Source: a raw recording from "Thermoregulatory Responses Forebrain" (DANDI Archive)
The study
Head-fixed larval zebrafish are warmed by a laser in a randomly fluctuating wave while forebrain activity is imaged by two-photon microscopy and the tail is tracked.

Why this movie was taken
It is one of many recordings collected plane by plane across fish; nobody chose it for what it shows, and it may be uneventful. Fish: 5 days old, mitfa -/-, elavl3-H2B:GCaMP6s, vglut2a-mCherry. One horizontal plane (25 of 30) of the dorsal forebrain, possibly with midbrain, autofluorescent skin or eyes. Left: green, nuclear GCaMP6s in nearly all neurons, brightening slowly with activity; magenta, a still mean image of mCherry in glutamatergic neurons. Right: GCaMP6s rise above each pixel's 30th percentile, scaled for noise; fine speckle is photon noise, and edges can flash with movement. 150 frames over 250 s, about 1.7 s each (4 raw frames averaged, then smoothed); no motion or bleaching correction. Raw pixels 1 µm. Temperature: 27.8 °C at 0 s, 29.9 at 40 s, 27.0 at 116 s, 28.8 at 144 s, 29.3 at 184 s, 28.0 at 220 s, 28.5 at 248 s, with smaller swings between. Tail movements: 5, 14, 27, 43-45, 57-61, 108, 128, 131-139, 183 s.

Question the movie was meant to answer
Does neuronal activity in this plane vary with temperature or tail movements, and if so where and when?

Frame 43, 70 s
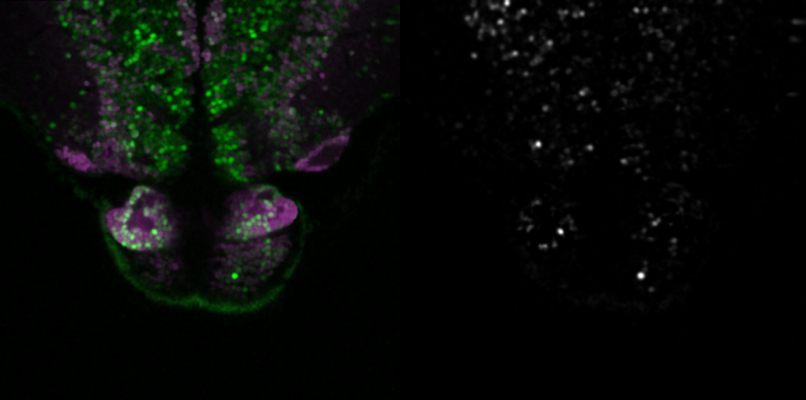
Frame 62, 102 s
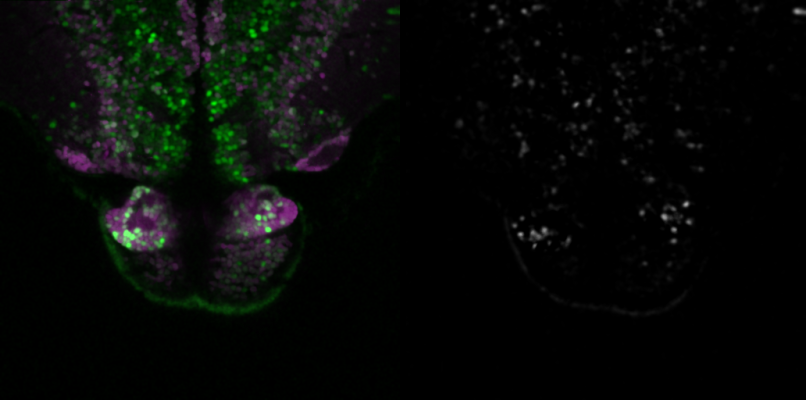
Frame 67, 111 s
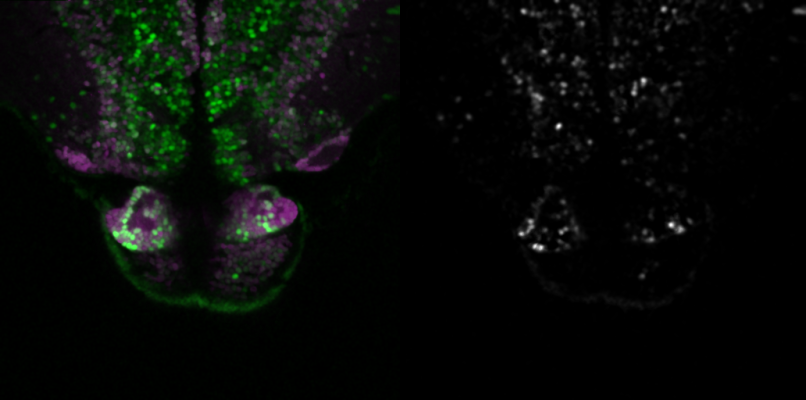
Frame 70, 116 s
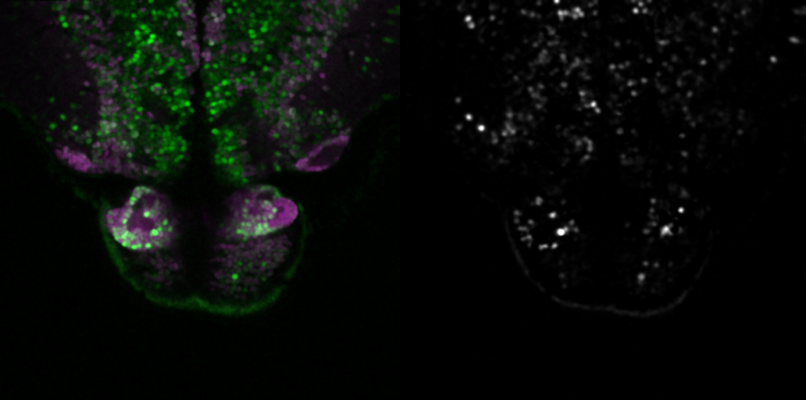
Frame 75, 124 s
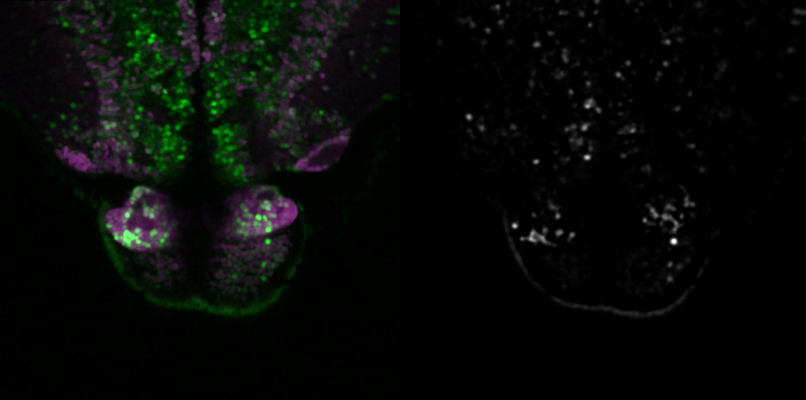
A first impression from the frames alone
Bilateral hind-edge neurons brighten in successive cool phases. Seen: compact paired groups are bright near 70-86, 114-119 and 151-163 s and return more weakly around 190 s, mostly without swims and while most other midbrain nuclei stay quiet. Their size and bilateral symmetry make shared neural input plausible. Temperature at peak varies from about 27 to 29 °C, so absolute temperature does not predict them. Inference: they may signal temperature relative to the recent past, or an intrinsic slow rhythm that happens to align. Their position at the field edge makes them sensitive to drift.

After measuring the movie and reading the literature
Five paired midbrain neurons brighten in cool phases
In one larval zebrafish, five neurons on the two sides of the midbrain brightened around most dips of a wandering temperature, even dips that were still fairly warm; the study's own paper already reports cooling-driven neurons as a class, and the passages read do not describe this group.

The decisive tests cannot be run here: no waveform is repeated, mCherry is a still image, and the one comparable fish shows nothing at the matching position (0 of 9 nuclei). The claim is therefore about five nuclei in one fish.

Those nuclei are real. Three lie left and two right of the midline, mCherry-dark, brightening by 3.4-7.6 times baseline. They have a peak within 5 s of a temperature trough in 31 of 40 nucleus-trough pairs, more than any of 430 surrogate temperatures gives (p 0.002). Five troughs, from 27.0 to 28.9 °C, engage all five nuclei, so absolute temperature is a poor predictor, as the reader said. Detrended activity opposes temperature at -0.61, and no surrogate matched this even when allowed its best of 234 midbrain clusters. Both sides pass alone, the right more weakly (-0.64, -0.47).

Much does not fit a simple cooling detector. The 52 s trough engages one nucleus, 172 s two, and 220 s none on the right; 16 of 47 peaks match no trough; the first minute is not significant (p 0.10). Right-hand cells often peak before the trough. Response does not scale with the drop, adapting filters fit poorly, and raw correlation is only -0.41. Left and right still correlate at 0.70 once temperature and its rate are removed. So a shared signal beyond temperature is seen; its cause is untested.

Could processing or movement make this? Averaging four frames and 1-2-1 smoothing blur timing by a few seconds but apply equally to neighbours, which do not follow temperature (median r -0.03). The 30th-percentile display was not used for traces, only as a fixed baseline per cell. The clip is an excerpt of a longer run, so eight troughs are all there are. Image shift follows temperature in six of six movies. Removing x-y drift leaves -0.51 (p 0.002); removing skin, global and neighbour signals too leaves -0.40 (p 0.012). Movement is thus unlikely, not excluded.

Other movies contain more cooling-locked nuclei than surrogates in five of five (16-34 nuclei, surrogate maximum 1-4), though not this group, and motion is not excluded there either.

The nearest known work is the source paper, PMC10310322, which reports slow-cooling neurons and cold-excited neurons in hind- and midbrain. What remains is the compact bilateral placement and unexplained shared gain, in one fish: a new case of a known kind. Two related papers could not be opened.

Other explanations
Intrinsic slow bilateral rhythm, or a state signal, that aligns by chance: about 13%. For: residual left-right r 0.70, 16 of 47 peaks without a trough, weak early minute. Against: 0 of 430 surrogates reach the lock even with cluster selection.
Temperature-driven movement, including z: about 9%. For: vertical image shift follows detrended temperature in 6 of 6 movies (r 0.37-0.74, main 0.57); removing drift, skin, global and neighbour signals weakens the lock to -0.40, p 0.012, beyond which some surrogates lie (minimum -0.52). Against: removing x and y drift alone leaves -0.51, p 0.002; 37 neighbours have median r -0.03; severalfold changes occur beside bright nuclei of unchanged shape.
Swimming: about 5%. r -0.13; suppression by swims near 43-61 s could explain the weak 52 s response, untested.
Direct effect of temperature on indicator or light: about 1%. The midbrain average does not follow temperature (r 0.09).

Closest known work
PMC10310322 (opened; source paper and nearest known): same recordings and stimulus; cooling- and cold-responsive classes, including midbrain. Left as possibly new: the compact bilateral placement of these five cells, the weak early response and the temperature-independent left-right covariation. All three rest on one fish.
PMC12151342 (opened, passages): re-uses mixed-selectivity neurons from that study to address behavioural feedback; no local cooling group in the passages read.
PMC5985529 and PMC10849091: tried, not in the open collection; either may hold a closer match.

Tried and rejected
First regions of interest were 6 px off because of the panel gap and mixed neighbours; redone. One-pole adapting filters, 3-100 s: weak. Absolute temperature: raw r -0.41. Swims: r -0.13. The detrending filter was chosen after the adapting filters disappointed; results at 8 and 20 s detrending were -0.66 and -0.52, and at 40 s -0.36, so the strong lock is to fast dips, not slow warming and cooling. Trough-versus-flank brightness ranks the five 1, 2, 3, 5 and 6 of 612, but its frames were picked around this group's events, so it is descriptive only.
Registration to rec_15976483 (mCherry r 0.87): 0 of 9 nuclei within 12 px and 0 of 19 within 18 px below -0.5, against 6% elsewhere; the mapped zone is largely dark, so depth or tilt may explain it. Four midbrain nuclei further forward there (3 left, 1 right) follow cooling (r -0.50 to -0.86 by half clip), but they were picked for it and are not a replication of position. Half-clip selection of midbrain cells: held-out median -0.59 there (12 cells), only -0.31 in the main movie (16 cells).

